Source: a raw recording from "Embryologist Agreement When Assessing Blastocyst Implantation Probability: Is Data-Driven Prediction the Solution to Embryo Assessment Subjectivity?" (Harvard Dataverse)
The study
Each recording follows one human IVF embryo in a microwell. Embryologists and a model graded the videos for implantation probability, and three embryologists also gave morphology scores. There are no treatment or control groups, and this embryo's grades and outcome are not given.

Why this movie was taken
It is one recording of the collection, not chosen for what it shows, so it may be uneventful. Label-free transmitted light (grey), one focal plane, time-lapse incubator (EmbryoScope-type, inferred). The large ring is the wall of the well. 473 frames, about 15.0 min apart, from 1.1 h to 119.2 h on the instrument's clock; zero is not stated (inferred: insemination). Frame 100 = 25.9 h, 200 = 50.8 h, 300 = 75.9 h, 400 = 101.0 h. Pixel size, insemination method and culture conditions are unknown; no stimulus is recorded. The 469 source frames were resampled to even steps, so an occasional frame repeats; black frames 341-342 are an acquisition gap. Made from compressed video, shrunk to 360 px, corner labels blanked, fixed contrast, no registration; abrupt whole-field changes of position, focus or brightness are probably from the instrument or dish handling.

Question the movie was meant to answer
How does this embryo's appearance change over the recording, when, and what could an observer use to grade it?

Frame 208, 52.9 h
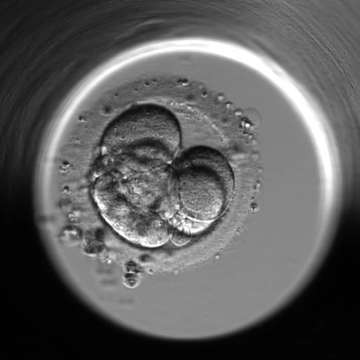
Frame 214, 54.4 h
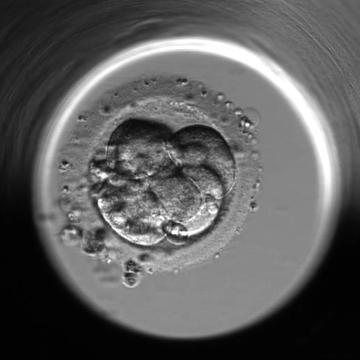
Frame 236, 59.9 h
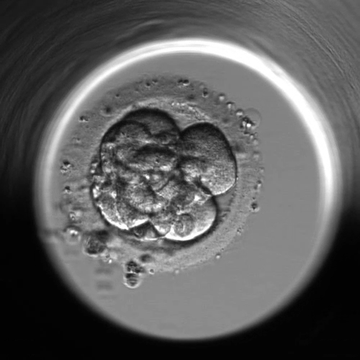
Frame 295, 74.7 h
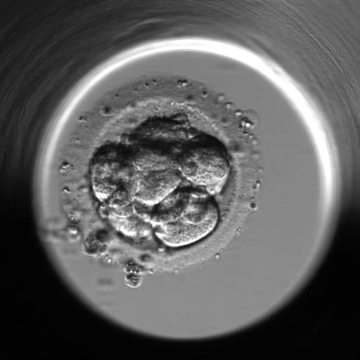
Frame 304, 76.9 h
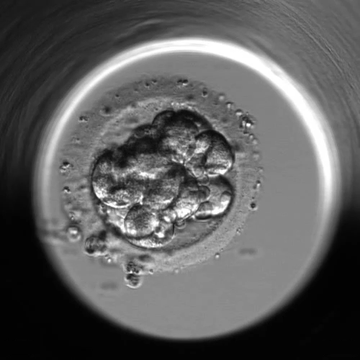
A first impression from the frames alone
A cell with two side-by-side discs later appears to yield more than two cells in under two hours. Seen: round discs lie in this cell from 57.4 h, one with a darker centre at about 62 h, and paired contours remain at 65-68 h. The cell parts at 74.9-75.2 h. A boundary then crosses one product by 76.2 h and a small round outline fronts the other by 76.7 h. Inference: if the discs were two nuclei, a binucleate cell entering mitosis could cleave multipolarly and give three or four outlines quickly. The notes considered a hidden second cell, but did not link the early discs to the odd division. Vacuoles, engulfed fragments or overlap remain plausible.

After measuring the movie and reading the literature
Cell with unequal twin discs divides; no tripling shown
One cell of a day-3 human embryo shows a large disc beside a fainter small one and later divides, but the extra cell outlines that follow can be explained by a neighbour already lying over it, so a three-way division is not shown.

The first reader linked two discs in one blastomere at 57-68 h to an apparent division into more than two cells at 75-77 h. This is one cell in one of four movies, and the tests that would settle it (other focal planes, a chromatin label, a membrane label) cannot be run. What is left is a large disc that is real, a small one that is only visual, and a third outline of unresolved origin.

A round disc emerges at 57.9 h; by 63.4 h it is about 20-24 px wide with a smaller outline of about 10 px against it, and both outlines can be seen until about 68 h. The large disc has more contrast than 97-98% of random positions at frames 240 and 250, and is borderline at 266; the small disc is matched by 24-30% of random positions. They are unequal, so if both are nuclei the published term is micronucleation, not binucleation. Against nuclei, no convincing nucleoli appear, though this movie resolves them in the pronuclei; a bleb of similar size disappears as the disc appears; and the upper-right cell also carries rings. Nucleus is still my first choice for the large disc, at about even odds.

The discs are lost between about frames 276 and 284. Rings at 288-296 cannot be linked to them, so no link between discs and division is shown.

The cell parts between 74.9 and 75.2 h with little drift or brightness change. A line then crosses the right product and a wedge stands apart by 76.7 h. A banded neighbour had overlain the parent since about 66 h, shared its outline at 73.7-74.2 h, and could no longer be identified at 75.2 h. That meets the first reader's refutation condition, a second cell already there. I could not track the neighbour into the wedge, and the wedge lies flush with the right product as a daughter might, so a three-way division stays possible, about 20%. Projection matters here: a single transmitted-light plane superimposes cells, and this alone could produce the extra outline, as it produces crossing contours in other embryos. A volume budget could not decide; its control returned 0.58 instead of about 1.

No clear disc pair was seen in 0 of 3 other movies' sampled frames. The record reports no such event; the article was unavailable. The nearest paper opened already reports multinucleation and direct cleavage, often together, with many such embryos reaching blastocyst, and late tripolar mitosis is published. Nothing new is established.

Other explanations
1. Multipolar (1-to-3) cleavage: for, the wedge is flush with the right product and separates within ~1.5 h of the furrow; against, pre-existing neighbour, only one furrow at 297, bottom product's extra contour disappears. About 20%.
2. Two-way division plus blebbing or fragment shedding: for, small round bodies at 303-311 and rings at 326-345; against, the wedge is large (~28 px). About 15%; remaining ~5% other.
3. Discs as an engulfed fragment or vacuole: for, the ~20 px bleb at 202-223 disappears as the disc appears, no nucleoli, similar rings in the upper-right cell; about 30%.
4. Discs belonging to another cell seen through this one, or contour overlap: about 20%.
5. Two equal nuclei, as proposed: disfavoured by the ~2:1 diameters (definition).
6. Drift, focus or repeats: debris moves <1 px, background 126-135, no near-identical consecutive frames; do not explain the main features.

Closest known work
Nearest: PMC4074839 (opened). Human time-lapse: multinucleation in 25% of embryos, direct cleavage in 26%, at least one fourth of embryos with direct and/or reverse cleavage also multinucleated, 56% of binucleated and 48% of 3+ nucleated embryos made freezable blastocysts. Same: the features the first reader proposed, and a blastocyst outcome. Differs: per-embryo counts in the passages read, not one late blastomere followed. Left as new: nothing established; at most one traced cell.
PMC9498959 (opened): defines micronucleation versus binucleation; 23.8% nuclear errors in transferred embryos, at the 2- and 4-cell stages.
PMC5575028 (opened): tripolar mitoses common in the first three cleavages; one late tripolar mitosis matched to excluded cells.
PMC9627164 (opened): vacuoles on days 3-4, a rival for the discs.
PMC11199590, PMC9643329, PMC7618924: not opened, openings seen; live chromosome imaging in human embryos.

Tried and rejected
Disc-contrast test against 150 random positions: supports the large disc at 240 and 250, borderline at 266, does not support the small one at any of 4 frames. Volume budget: its control failed. Tracking discs from 270 to 296: lost at about 276-284. Tracking the neighbour into the wedge through 291-302: broken at 296-298. Drift, repeat and brightness checks: no artefact explaining the event. Internal comparison: upper-right cell also has several rings at 260-292 before its own division. Not possible here: other focal planes, chromatin or membrane label.

